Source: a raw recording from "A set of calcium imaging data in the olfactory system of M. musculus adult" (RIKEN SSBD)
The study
In vivo two-photon GCaMP imaging (Olympus FV1000) of the adult mouse olfactory system, from sensory neurons to mitral/tufted cells, comparing activity during nasal airflow (natural breathing, artificial sniffing or continuous flow) and during odors at several dilutions.

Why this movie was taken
It is one of a series testing amyl acetate/valeraldehyde mixtures under periodic or continuous airflow. Here the label indicates mixture 'AAval' at 1:100000 (proportions unknown) with continuous airflow instead of sniff pulses; the odor itself may be pulsed. The target is olfactory bulb mitral/tufted cells, inferred to be dendrites in glomeruli; GCaMP variant not recorded. Both panels show the same 509 x 24 µm strip, 0.66 µm per pixel. Top: fluorescence in gray, fixed contrast, lightly smoothed. Bottom: dF/F against the mean of 41-46 s, blurred 4 µm: black no change, red +30%, yellow +80%, white +150% or more, blue -25%, cyan -50%. 188 frames, 0.106 s apart, each the mean of 3 scans, cover 41.0-60.8 s of a 315 s recording. Odor onset, first of six, is put at about 48 s, but this is inferred from signal timing in sampled trials of the series, not recorded. No motion or bleaching correction. The recording was not selected for its content and may be uneventful.

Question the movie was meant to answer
Does fluorescence along the strip change around the odor presentation under continuous airflow, and if so where, when and in which direction?

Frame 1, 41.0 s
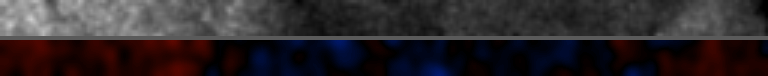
The strip probably crosses several glomeruli of the olfactory bulb, where mitral and tufted cells spread their apical dendritic tufts. In the mouse, sensory neurons carrying the same odorant receptor converge on a glomerulus and release glutamate onto these tufts. Depolarization and spikes then let calcium in, and GCaMP brightens. Periglomerular and short-axon cells shape this input through inhibition, so an odor can raise calcium in some glomeruli and lower it in others. Sniffing normally delivers odor in pulses and also drives mechanosensitive sensory neurons; steady airflow removes that rhythm. The experiment asks how the tufts respond to a dilute amyl acetate/valeraldehyde mixture without it.

The tufts are now at rest, about 7 s before the inferred odor onset. Dense labelled neuropil fills one end of the strip, with a smaller patch near the other; the dim stretch between them may be sparsely labelled tissue or less active glomeruli. Both brighter regions sit slightly above their own baseline mean, and much of the middle slightly below. This weak pattern roughly follows the anatomy, so it may reflect spontaneous or airflow-driven activity, but a small tissue shift or slow drift could produce it too. One frame cannot separate these.

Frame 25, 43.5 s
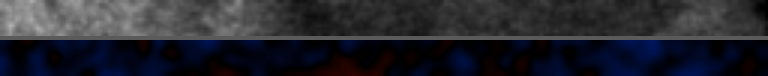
The tufts stay at rest, and no glomerular region holds a rise or fall. The slight elevation over the two brighter patches at 41.0 s was gone within about 0.4 s, which argues against the slow drift I suggested. Weak changes continue, but each lasts only one to three views: the outer dense neuropil falls to about −8% at 41.5 s and rises again to about +5% at 41.9 s, and the neuropil bordering the dim tissue rises to about +6% near 42.1 and 43.0 s. By 43.5 s most of the strip sits just below its mean.

This flicker is small but not random in place. The outer dense neuropil, the border neuropil, the dim stretch and the smaller bright patch each tend to brighten and dim as a unit, mostly out of step with one another. Mitral and tufted tufts sharing a glomerulus would behave this way when they fire spontaneously, whereas movement of the whole tissue would shift the regions together. Steady airflow is producing no obvious sustained or rhythmic calcium signal here, and any odor response must exceed this fluctuation and persist.

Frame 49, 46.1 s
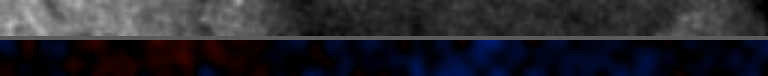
The tufts remain near rest, but part of the dense neuropil, between its middle and its border with the dim tissue, rises weakly several times. It reaches about +7% at 45.0–45.2 s, about +6% at 45.6 s and +8% at 46.0 s, dropping to about −6% at 45.8 s. These are separate brief rises within one territory rather than a single rise lasting a second. The border neuropil rises separately, to about +5% at 45.5–45.7 s.

Loose bursts of spontaneous mitral/tufted firing, or of sensory input driven by the steady airflow, could produce such rises. The outer dense neuropil is down when its neighbour is up at 45.0 and again at 46.0 s, which is hard to explain by sideways movement of the tissue, although a local focus change is not excluded.

Briefer increases at 44.4 s, at the far end of the dense neuropil and just inside the dim tissue, have largely faded by 44.8 s. The dim tissue ends slightly below its mean, without a sustained fall that would suggest inhibition. All this precedes the inferred odor onset, so it more likely shows background than an odor response.

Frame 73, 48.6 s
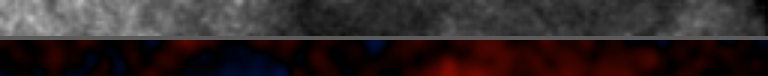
The tufts in the dim stretch may be starting to respond, but it is too early to separate this from background. At 48.6 s, just after the inferred odor onset, calcium signal rises together across a broad part of this tissue, from its middle toward the smaller bright patch, where it was near or just below baseline 0.4 s earlier. The dense neuropil stays mixed, so the rise is regional rather than a brightening of the whole strip.

If odor is arriving, receptor-matched sensory axons would be releasing glutamate onto these tufts, and steady airflow could deliver it without a sniff. However, much of the same tissue rose almost as strongly at 46.9 s, weakened by 47.4 s and was back near baseline by 48.2 s, probably before odor. Spontaneous activity or slight tissue movement could therefore explain both. A rise near the dense neuropil's border at 47.8 s was equally brief. Persistence or further growth would favor odor.

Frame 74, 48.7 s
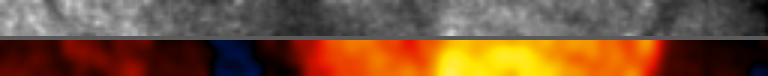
The tufts in the dim stretch are now strongly activated, almost certainly by odor. Within about 0.1 s their calcium signal jumps from near baseline to roughly +40–90%, far above any earlier flicker. The rise has two adjoining domains: a stronger one toward the smaller bright patch, where the weak rise at 48.6 s was probably the leading edge, and a weaker one toward the dense neuropil, which was near baseline then. Their abrupt borders, about 90 and 145 µm apart, suggest neighbouring glomeruli, the larger perhaps more than one.

Receptor-matched sensory axons are probably releasing glutamate nearly synchronously, without a sniff to time them. In other studies, excitation among tufts within a glomerulus helps make such onsets steep. The inner dense neuropil is also just beginning to rise, to about +13%, well outside its earlier flicker, so it may be joining late. The border neuropil and smaller bright patch stay near baseline, so movement of the whole tissue is unlikely and their receptors may be poorly matched. No clear inhibition appears. The dim stretch was evidently labelled but quiet, not simply sparsely labelled.

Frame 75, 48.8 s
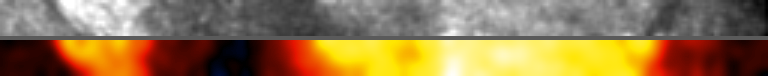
A second glomerular territory has joined the response, about 0.1 s behind the first. Tufts in the inner part of the dense neuropil climb from about +13% to an average of +50%, and up to +70%, across about 55 µm. Their curved border suggests a single glomerulus. The outer end of the dense neuropil stays near baseline, within its earlier flicker.

The two adjoining domains keep climbing. The weaker one has nearly doubled to about +80%, and the stronger reaches about +80–125%, so part of their earlier difference was timing.

Staggered onsets could reflect receptor sensitivity: as odor builds up in the nose, better-matched sensory axons reach threshold first. In other work, onset latency of juxtaglomerular cells depended mainly on their glomerulus, within a spread of about 150 ms (PMC6397951), a range that includes this lag. Slower local recruitment of the tufts could also contribute.

Tissue between the responding territories and the smaller bright patch rise little, so activation is glomerulus-specific rather than a spreading wave. The faint dip in that intervening tissue has not deepened, so there is still no clear inhibition.

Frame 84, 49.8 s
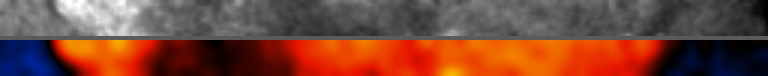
The odor-driven tufts do not hold a steady plateau: their calcium falls, rebounds and falls again. The two adjoining domains peak near 48.9 s at about +85–110%, drop to roughly +35–40% by 49.3 s, recover to about +75–95% near 49.6 s and are down to about +40% by 49.8 s. The dense-neuropil glomerulus peaks in almost the same views (about +90%, then +70%), but it rises and bottoms about 0.1 s later in both cycles, so its lag looks like a property of the circuit or its input, not just of first odor arrival.

Two cycles about 0.6 s apart suggest a rhythm, absent at rest. A second recording of this strip under continuous airflow shows two peaks at nearly the same spacing, so a paced stimulus, such as pulsed odor, is more likely than chance firing. Intrinsic tufted-cell bursting or inhibition could still shape the dips.

The outer dense neuropil also swings: up about 10% at 49.4–49.5 s, then down to about −14% at 49.8 s, deeper than any earlier flicker. This is the first plausible sign of lateral inhibition, though none of the interneurons that would deliver it is seen. The neuropil beside the responding glomerulus and the smaller bright patch rise only briefly, to about +20–25%.

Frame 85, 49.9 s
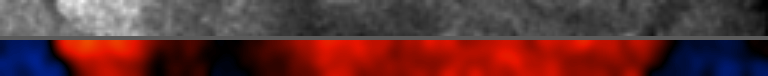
The responding tufts are still in the falling phase of their second cycle. In about 0.1 s, the stronger domain drops from about +44% to +23%, catching up with the weaker one, which goes from about +37% to +22%. The dense-neuropil glomerulus falls by a similar share, from about +40% to +25%. All remain above baseline within unchanged borders.

So rapid a loss suggests that spiking and calcium entry have nearly paused, leaving calcium clearance and GCaMP unbinding to set the decay. Fading sensory input, local inhibition or both could cause the pause.

Both flanks are now below baseline. The outer dense neuropil holds its dip of about −14%, which exceeds its earlier flicker, while the smaller bright patch slips from near baseline to a more even fall of about 9%. Lateral inhibition could outlast its neighbours' peaks, but the patch's new dip is only just beyond its earlier range and a slight focus change could contribute. It needs to persist to count as suppression.

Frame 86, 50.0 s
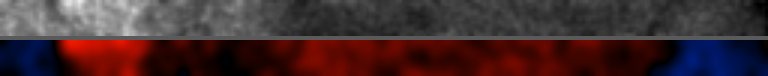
The two adjoining domains have nearly stopped responding: their tufts lose more than half of what calcium signal remained in 0.1 s, ending at roughly +10%. This is well below the first trough (+35–40%), so the second cycle is not simply repeating the first. Sensory drive may be fading, or inhibition may be deepening. A third rebound would favor a continuing rhythm. Such a fast loss leaves little room for continued spiking and is quick even for GCaMP decay.

The dense-neuropil glomerulus falls more gently, to about +18% on average, and is now the most active territory. Its lag therefore extends through the decay, as later or longer-lasting input would produce.

The smaller bright patch deepens its dip to about −12%, now beyond its earlier flicker, while the outer dense neuropil's dip halves. Persistence makes suppression of the patch somewhat more plausible, but two frames remain weak evidence.

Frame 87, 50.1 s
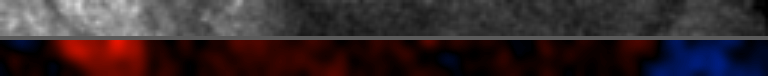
The tufts in the two adjoining domains have now almost fully recovered from the second cycle. Their calcium signal drops to within about 5% of baseline and becomes patchy, so the stronger and weaker domains can no longer be told apart. Spiking has probably almost stopped, leaving GCaMP to shed the last of its calcium. A third cycle at the earlier spacing should already be rising by this time, so the lack of any rebound begins to count against a continuing rhythm.

The dense-neuropil glomerulus barely declines further, at about +16% within the same border. Its slower decay suggests its own longer input or weaker inhibition, since a whole-strip change would have lowered it too.

The outer dense neuropil is back near baseline although this neighbour is still raised, which weakens the case for simple lateral inhibition between them. The smaller bright patch stays about 11% down for a third frame, making real suppression more plausible, though a local focus change remains possible.

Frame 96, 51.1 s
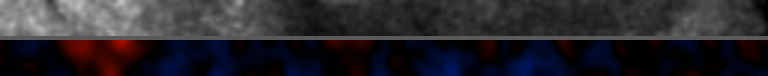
The two adjoining domains do not fire a third cycle. Their tufts reach baseline or just below by 50.3 s, when the earlier spacing predicted a rebound, and change by only a few percent afterward. Sensory drive has probably ended or fallen below threshold. Their slight undershoot, to about −6% at 50.4 s, could reflect lingering inhibition, but it is close to the flicker.

The dense-neuropil glomerulus outlasts them, falling slowly from about +16% at 50.1 s to about +7% at 51.1 s. It does not simply decay: small rises at 50.3 s (about +20%) and 50.7 s interrupt the fall. The first comes close to when its own third cycle was due, so weak residual drive may persist here, though noise could contribute. Because this glomerulus lost most of its peak signal within 0.4 s just before, continued input explains the tail better than calcium clearance alone.

The smaller bright patch stays about 7% down on average from 50.0 to 50.9 s, with one brief return toward baseline at 50.3 s, and recovers by 51.0 s. This is longer than any dip before the odor, and a second continuous-airflow recording of the strip shows much the same dip. Suppression lasting about a second is therefore likely here, though an odor-linked focus change is not excluded.

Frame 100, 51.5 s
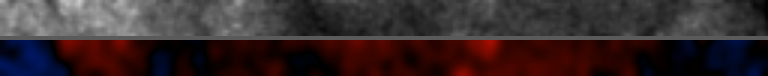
The two adjoining domains may be re-engaging after their quiet spell. Their tufts go from baseline or just below at 51.1 s to a faint, patchy rise at 51.3–51.4 s, then to a broad rise of about +6–8% at 51.5 s, filling nearly the same territory as the odor response. This is slightly larger than any rise there before the odor, so weak sensory drive is possible. However, these two domains usually fluctuate together, even at rest, so the shared territory alone is not evidence of odor. Similar rises preceded both a quick fade at 46.9 s and the strong response at 48.7 s, so only growth would establish another odor response.

Tufts in the neuropil bordering the dim tissue rise first, reaching about +10% at 51.3–51.4 s, and are already fading as the domains rise. This brief activity could be spontaneous, as in earlier border rises. The dense-neuropil glomerulus stays about +5–8%, supporting continued weak input rather than calcium clearance alone. The outer dense neuropil dips to about −9% at 51.5 s, and the smaller bright patch only slightly; their fluctuation does not establish inhibition.

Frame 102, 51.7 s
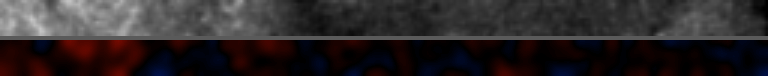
The two adjoining domains do not develop a second odor response. Their tufts' broad rise of about +6–8% weakens to about +4–5% by 51.6 s and is at baseline by 51.7 s. Like the rise at 46.9 s, it faded instead of growing, which weakens the case for renewed sensory drive. A brief spontaneous burst or a small residual input too weak to recruit the tufts could each explain it.

The dense-neuropil glomerulus stays about +6–7%, though less evenly. It is still the only territory with a lasting tail, which fits continued weak input better than calcium clearance alone.

The outer dense neuropil goes from about −7% to slightly above baseline in about 0.1 s, while its neighbour is still raised. It flickered this quickly before the odor too, so single brief dips there are poor evidence for lateral inhibition.

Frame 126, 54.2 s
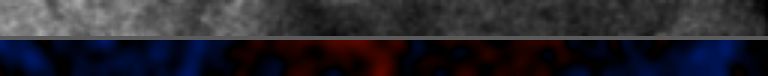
The odor response has now ended in its last holdout. The dense-neuropil glomerulus keeps a weak rise of about +4–8% until about 52.4 s, is near baseline by 52.9 s and, after small fluctuations, slightly below at 54.2 s. Its tufts thus stayed raised roughly 2 s longer than the two adjoining domains. Better-matched receptors would not easily explain both this tail and its later onset; lingering weak input or weaker local inhibition fits better, with calcium clearance finishing the decline.

The neuropil bordering the dim tissue stays about 5–10% down from 52.1 to 53.0 s, then returns toward baseline. Inhibition after its brief burst at 51.3 s is possible, but the dip is small. The outer dense neuropil drops to about −13% at 53.0 s and is up slightly at 53.4 s; the smaller bright patch changes the same way but less. Such brief swings do not establish suppression.

At 54.2 s, tufts in the domain nearer the dense neuropil rise weakly, by about 3% on average and more in one spot. Similar rises have faded before, so this is not yet a new odor response.

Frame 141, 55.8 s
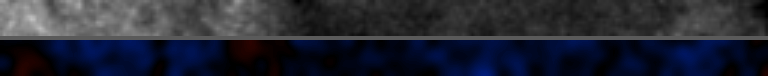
The tufts are back to background activity, and no second odor response develops. The rise in the domain nearer the dense neuropil at 54.2 s has gone by 54.6 s, like the earlier brief rises in this tissue.

The most persistent change is in the neuropil bordering the dim tissue. Its tufts are raised by about 5% at 55.2–55.3 s and again at 55.5–55.7 s, then shrink to one faint spot by 55.8 s. This region has flickered repeatedly, including before the odor, so a loose burst of spontaneous mitral/tufted firing is more likely than renewed odor drive. A rise deeper in the dense neuropil at 55.0 s is briefer still.

The smaller bright patch rises by only a few percent between 54.6 and 55.0 s, then dips to about −10% at 55.7 s, again without lasting suppression. By 55.8 s most of the strip sits about 3–8% below baseline. Reduced spontaneous firing after the odor is possible, but so widespread a dip could equally be a slight focus shift or bleaching.

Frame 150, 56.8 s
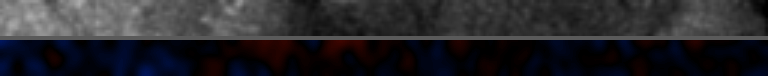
The tufts remain in background activity, and no glomerulus starts another odor response. The strip-wide dip at 55.8 s has largely gone by 56.0 s, too fast a recovery for bleaching and hard to reconcile with lasting post-odor suppression, so of the causes I suggested, a brief focus shift fits best.

The two flanks then rise weakly. The outer dense neuropil is up by about 9% at 56.0 s and at baseline by 56.2 s, while the smaller bright patch builds to about +5% until 56.2 s and fades by 56.4 s. Each flank follows its own time course, so small spontaneous bursts are possible.

The dense neuropil inside the outer end, including the glomerulus that responded to odor, dips about 8% at 56.5–56.6 s and partly recovers, while the outer end stays less affected. Meanwhile, a small group of tufts in the neighbouring dim tissue is raised by only a few percent from 56.5 to 56.8 s, when the border neuropil returns to baseline. This is again probably loose spontaneous firing; nothing shows that it causes the dip.

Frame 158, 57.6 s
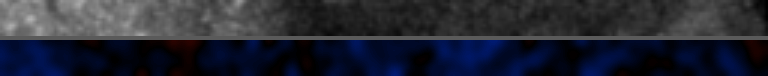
The outermost tufts of the dense neuropil fire what is probably a brief spontaneous burst. Their calcium signal goes from near baseline at 57.1 s to roughly +13% at 57.2 s, stays raised at 57.3 s, and is just below baseline by 57.4 s. The rise stops at the same sharp border in both views, about 35 µm in from the strip's end. This tissue rose and fell as one unit before the odor too, so these tufts probably belong to a separate glomerulus only partly inside the strip. It changed by only about 10–15% during the odor response, so a delayed odor response is unlikely. The fall is quick for GCaMP, so a slight focus change could contribute, although the adjoining neuropil does not rise with it.

Elsewhere, the inner dense neuropil rises by a few percent at 57.1–57.2 s, which is flicker-sized. By 57.6 s most of the strip dips slightly, as at 55.8 s, which again need not mean inhibition.

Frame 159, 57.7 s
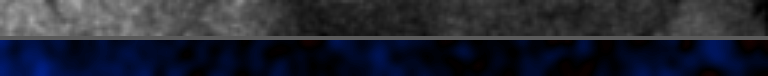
The tufts stay in background activity, and no glomerulus begins a response. The slight dip at 57.6 s does not hold in the domain toward the smaller bright patch: its tufts go from about 6% down to about 2% down within 0.1 s. Such a brief, small dip is better read as noise or a slight focus change than as inhibition. The inner dense neuropil is also just below baseline.

The outermost dense neuropil, which rose briefly at 57.2 s, is about 11% down and has been falling since 57.5 s. Reduced firing after that burst, perhaps through local inhibition, is possible. However, the neighbouring neuropil and smaller bright patch are also weakly down, by about 6–7%, so a shared cause such as focus could contribute. The dip would have to persist in this tissue alone to suggest real suppression.

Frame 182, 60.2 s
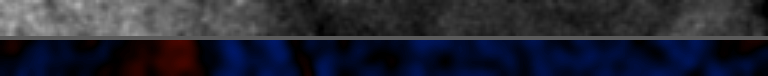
One territory of the dense neuropil rises weakly twice, probably through small spontaneous bursts. About 40 µm of tissue reaches roughly +6–9% at 58.6–58.7 s, is patchy around or below baseline for the next second, then rises again to about +5–7% at 60.2 s. It lies between the glomerulus that responded to odor and the neuropil bordering the dim tissue, and it was only weakly raised during the response. The responding glomerulus itself stays at baseline both times, as do the two domains that led the response or just below, so this is not a second odor response. The same territory made rises just as large at 45.1 and 46.0 s, before the odor, so nothing suggests that odor left it more excitable.

The border neuropil is weakly raised at 58.7–58.9 s, partly together with this territory, and about 8% down at 60.2 s. It therefore does not alternate with its neighbour in any regular way, and no local inhibition between them is shown.

The outermost dense neuropil is about 12% down at 58.7 s, slightly up by 59.0 s and up about 9% at 59.5 s. Its dip therefore did not become lasting suppression.

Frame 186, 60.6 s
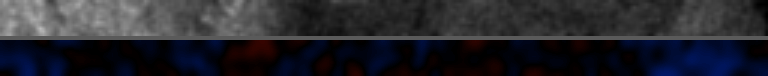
The second brief rise, in the neuropil between the odor-responding glomerulus and the border, is ending. Its tufts hold about +6% at 60.3 s within the same borders, shrink to a smaller group at 60.4 s and are near baseline from 60.5 s. Confinement to one territory over several views makes spontaneous firing, or weak input to that territory alone, more likely than noise. The odor-responding glomerulus and the two domains that led the response stay at or slightly below baseline, so this is not a second odor response.

The border neuropil, about 9% down at 60.3 s, is still about 6% down at 60.5 s and returns to baseline by 60.6 s, slightly above it in one strip. It recovers only after its neighbour's rise has faded, so release from simple inhibition would have to lag; independent firing is at least as likely.

The outer dense neuropil is near baseline at 60.4–60.5 s and about 5% down by 60.6 s, while the smaller bright patch fluctuates and ends about 8% down. Neither change shows lasting suppression.

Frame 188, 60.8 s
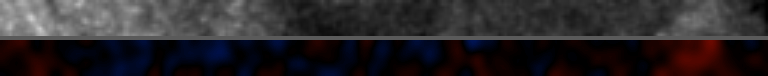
The tufts of the smaller bright patch may be starting a brief burst, but the movie ends too soon to tell. Their calcium signal goes from about 8% down at 60.6 s to near baseline at 60.7 s, then to roughly +6–9% across about 35–40 µm at 60.8 s. Spontaneous firing or weak local input could do this. The outermost dense neuropil is also slightly raised at the same moment, by about 3%, so a slight focus change remains possible, although the tissue between them does not rise. The patch's dip was again not lasting suppression.

The border neuropil is back at baseline. The territory that rose at 60.2 s, the odor-responding glomerulus and the two domains that led the response are all near baseline too. The response from 48.7 s therefore remains the only strong, glomerulus-specific activation here. Apart from the patch's roughly one-second dip just after that response, no lasting decrease stands out from the flicker.

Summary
Olfactory sensory axons carrying the same receptor converge on a glomerulus and excite mitral/tufted-cell dendrites, whose calcium GCaMP reports; local interneurons shape the output. Borders here suggest such glomeruli, but cell and glomerular identities are inferred. From 41.0 to 48.6 s the tufts showed only weak flicker under steady airflow, each territory largely fluctuating as its own unit. At 48.7 s two adjoining domains in the dim middle stretch activated abruptly, averaging about +85–110% at 48.9 s. A glomerulus in the inner dense neuropil followed about 0.1 s later and reached about +90%. All three dipped and rebounded, with peaks near 48.9 and 49.6 s. The two domains were near baseline by 50.1–50.3 s, whereas the dense-neuropil glomerulus stayed weakly raised until about 52.4 s. The smaller bright patch sat about 7% down from 50.0 to 50.9 s. Afterwards only flicker-sized changes appeared. Receptor-specific odor input best explains the strong response, with circuit inhibition possibly shaping its dips.

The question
Largely answered. Fluorescence clearly rises around the inferred odor onset: in the two middle domains from 48.7 s and, mainly from 48.8 s, the inner dense neuropil, while the outer neuropil and smaller bright patch change little. The 41.0 s frame shows the quiet state, 48.8 s the response, 51.1 s the lingering tail and 56.8 s the return to background. Decreases are small. Two exceed the earlier flicker: a brief one in the outer dense neuropil (about −14% at 49.8 s) and the patch's one-second dip, which a second continuous-airflow recording of this strip repeats. They make suppression likely but do not show its mechanism, and a focus change is not excluded. Odor timing is inferred and no odor-free recording was compared. Two recordings of the strip with periodic airflow show what steady flow removes: there the outer neuropil, the tissue beside the responding glomerulus and the smaller patch pulse by roughly 15–30% every 0.6 s before odor, whereas here they do not. The middle domains respond about equally in both.

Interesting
1. *Two cycles about 0.6 s apart without sniff pulses.* The second continuous recording repeats them at nearly the same spacing, close to the artificial sniff interval of the periodic ones. I am confident of the rebound. Pulsed odor is the simplest cause; residual breathing or inhibition-paced bursting is possible. Record odor concentration and breathing across all six trials, then block local inhibition.

2. *One glomerulus starts later and lasts longer.* The dense-neuropil glomerulus lagged by about 0.1 s, as in the other three recordings checked, and outlasted its neighbours by about 2 s. A similar tail appears in the second continuous recording but not as a raised average in the two periodic ones, so it is unlikely to be slow calcium clearance alone. Longer input, weaker inhibition or a response to a different mixture component could cause it. Present each component alone at several dilutions, and image sensory axons and tufts together at higher speed.

3. *The territories that respond least to this odor respond most to airflow.* Under periodic flow the flanks pulse strongly, while under continuous flow they change little during odor and the patch then dips. Airflow and odor may thus engage partly separate glomeruli, perhaps with inhibition from the odor-driven ones. Confidence is good for the airflow contrast and low for inhibition. Vary flow without odor in the same animal, using a calcium-insensitive label to track movement and focus, and then silence periglomerular or short-axon cells.

